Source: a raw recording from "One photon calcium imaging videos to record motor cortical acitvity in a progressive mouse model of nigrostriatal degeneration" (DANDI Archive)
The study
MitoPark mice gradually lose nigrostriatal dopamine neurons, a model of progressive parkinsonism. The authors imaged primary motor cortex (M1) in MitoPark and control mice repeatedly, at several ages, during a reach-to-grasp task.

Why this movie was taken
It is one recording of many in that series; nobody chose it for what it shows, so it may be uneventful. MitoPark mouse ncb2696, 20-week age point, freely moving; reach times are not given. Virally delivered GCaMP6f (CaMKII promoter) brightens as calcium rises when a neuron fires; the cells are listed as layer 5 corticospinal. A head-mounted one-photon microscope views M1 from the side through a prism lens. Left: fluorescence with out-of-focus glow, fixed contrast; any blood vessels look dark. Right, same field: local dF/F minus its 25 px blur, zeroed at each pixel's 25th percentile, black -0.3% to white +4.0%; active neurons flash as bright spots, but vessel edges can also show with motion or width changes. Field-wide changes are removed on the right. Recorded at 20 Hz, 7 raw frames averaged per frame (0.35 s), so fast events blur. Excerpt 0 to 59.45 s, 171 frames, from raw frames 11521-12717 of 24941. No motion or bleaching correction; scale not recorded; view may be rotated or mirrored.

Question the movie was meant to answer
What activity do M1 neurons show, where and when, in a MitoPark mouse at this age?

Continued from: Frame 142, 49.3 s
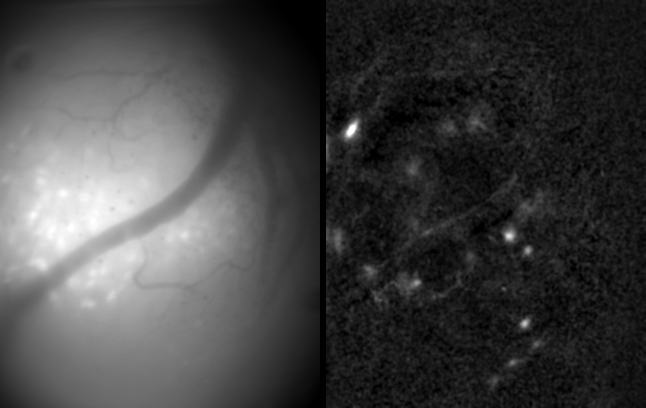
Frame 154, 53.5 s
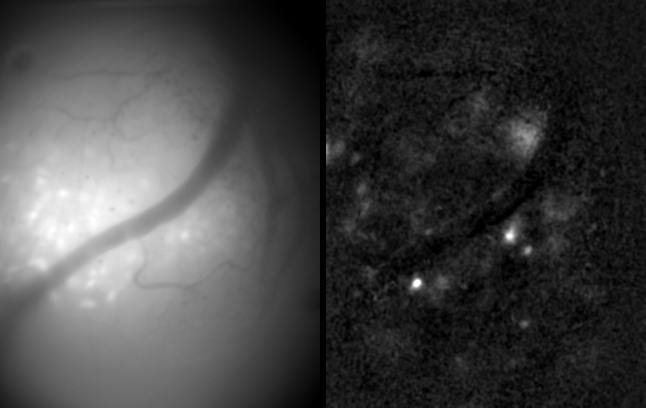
Layer 5 firing settles into two neurons on the same side of the vessel while diffuse activity builds across it. A small-cluster cell flares by 50.0 s and stays active, dipping at 51.1 and 52.5 s before recovering by 53.2 s, so repeated bursts probably sustain it. The dominant sparse-patch neuron revives by 50.8 s, then weakens to less than half that level at 53.2 s and starts to rise again at 53.5 s. Its compact neighbour falls silent by 51.4 s, returns at 51.8 s and peaks at 52.8 s as the main cell dims, so any input they share does not lock their firing.

At the outer dense edge, the elongated cell decays from 50.0 s, and the compact cell near the fine branches gives one burst at about 51.8 s. The far group beyond the side branch also fades, leaving one weak source.

A broad glow near the fine branches appears by 50.7 s and spreads toward the dense patch, then a stronger one emerges at the vessel's upper bend by 53.5 s; both are probably deeper cells or neuropil. The vessel and a fine branch look darker then, but no clear width change accompanies this, so a small shift or surrounding neuropil calcium could explain it.

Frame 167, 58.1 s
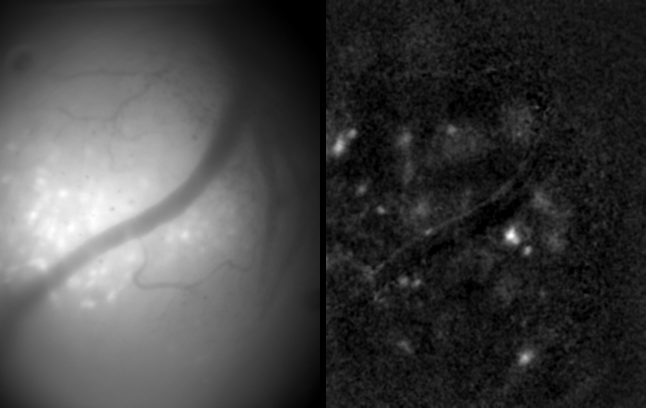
Layer 5 firing remains anchored in two sparse-patch neurons, while their partners change. The dominant one intensifies by 54.9 s, is still strong at 56.0 s and then declines to about two thirds of its peak by 58.1 s, so its bursts are probably becoming sparser. Its compact neighbour rises more slowly, peaks around 56.0 to 56.7 s and then fades, which fits partly shared but separately gated input.

The small-cluster cell runs down by 56.7 s, before an adjacent member joins at 57.4 s. On the dense side, firing moves from an inner cell and two outer cells at 56.0 s to another cell at 56.7 to 57.4 s, then to a pair at the outer edge. Far beyond the side branch, a cell emerges by 57.4 s and strengthens.

The glow at the vessel's upper bend decays over several seconds, suggesting deeper cells or neuropil quieting gradually. From 54.9 s the vessel has one bright and one dark wall, favouring a slight sideways displacement. The bright line runs along the wall, whereas the thin line once seen at the dense-side source crosses the vessel, so it cannot explain that line.

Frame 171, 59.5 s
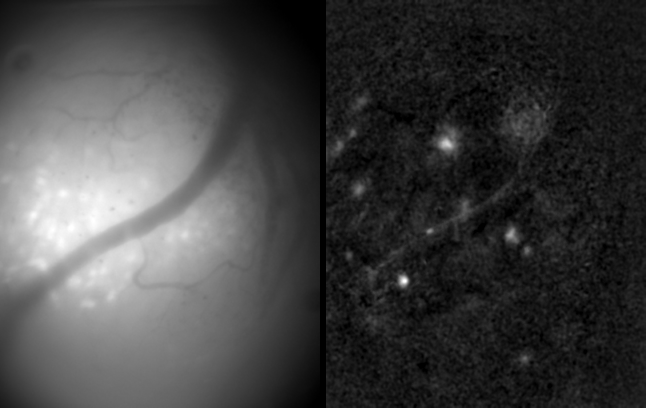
Layer 5 firing hands over once more as the dominant sparse-patch neuron winds down. It holds until 58.4 s, then declines through 59.5 s, as expected if its bursts become sparser. Its compact neighbour instead dips and recovers before weakening, so their firing again separates. The outer dense-edge pair and the cell far beyond the side branch also decay.

Meanwhile, one small-cluster cell flares between 58.8 and 59.1 s while its weakly active partner stays quiet. Near the fine branches, a compact core emerges from diffuse signal by 58.8 s and persists, probably a firing neuron amid scattered light or active neuropil. Another dense-side cell joins at 59.1 s. The glow at the vessel's upper bend brightens slightly again, to about half of its earlier peak, so it may not have finished.

The vessel's dark wall fades but its bright line remains, suggesting partial return from displacement. Over the minute, activity was mostly staggered, with occasional overlap; without control or reach data, this cannot be attributed to dopamine loss.

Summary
Layer 5 corticospinal neurons integrate cortical, thalamic and sensory input and send commands to the spinal cord. Their bursts admit calcium, which GCaMP6f reports. From 0 to 23 s, activity was sparse and passed between cells, with one sparse-patch neuron firing in repeated episodes. Several cells on both sides of the large vessel overlapped at 23.1 s, just before the labelled tissue shifted (23.8 s). Tissue glow rose 1 to 2% by 24.5 s, activity was widespread at 25.2 s, and by 25.5 s the vessel was 3 to 4% wider with a darker core, a dilation that slowly and mostly reversed. From 27 s, firing became a relay of staggered bursts. From about 33 s a second sparse-patch neuron, closer to the vessel, became the most persistent source, and it was declining by 59.5 s. The early neuron was almost silent from about 28 to 44 s, then fired again beside it. Both keep their rises in raw fluorescence after correction for tissue movement, which supports real calcium entry.

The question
The movie answers this partly. It shows which sites were active and when: sparse activity at 0.0 s, widespread activity at 25.2 s, separate bursts across both patches at 34.3 s, a few strong cells at 46.2 s, and a handover to other cells at 59.5 s. Most bursts were staggered, with occasional overlap, and several cells were re-driven for seconds. The 25.2 s frame is least certain because displacement and blood volume add to its signals. Two control recordings at the same age point also have only a few strongly active sites per frame among many used over the minute, so sparse, changing activity is not special to this mouse; contrast differs between movies, so rates cannot be compared. The movie cannot give spike counts, depth or reliable synchrony, and cells active most of the time would be underestimated by the baseline. Without reach times or matched comparisons, it cannot link activity to reaching or dopamine loss.

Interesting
1. Two neighbouring sparse-patch neurons exchange dominance (before 24 s versus after 33 s) and sometimes rise together (46.5 s), yet their traces correlate only weakly (r about 0.3 from 44 s). This could mean shared input with separate gating. Confidence: high for two cells, low for the mechanism. Test: extract both traces with scattered light removed over the full recording, and compare their correlation with that of distant pairs, aligned to reaches.

2. Overlapping firing came first, then the tissue shift, a brief field-wide rise, and vessel dilation within about 2 s (23.1 to 25.5 s). This could be movement-related drive with neurovascular coupling; in awake mice, locomotion dilates cortical arteries and blood volume trails pyramidal-cell calcium [PMC7556878]. Confidence: high for the widening, low for its cause, from one event and a vessel of unknown type. Test: average many shifts against video or accelerometer data, with a calcium-insensitive fluorophore controlling for motion and blood.

3. A broad glow at the vessel's upper bend appeared by 53.5 s, decayed over seconds and returned weakly by 59.5 s, while compact cells followed their own timing. It could be dendritic or neuropil activity, or deeper cells. Confidence: moderate that it is not one in-focus cell, low on its source. Test: two-photon imaging there, or soma-targeted GCaMP, which should abolish a neuropil glow.

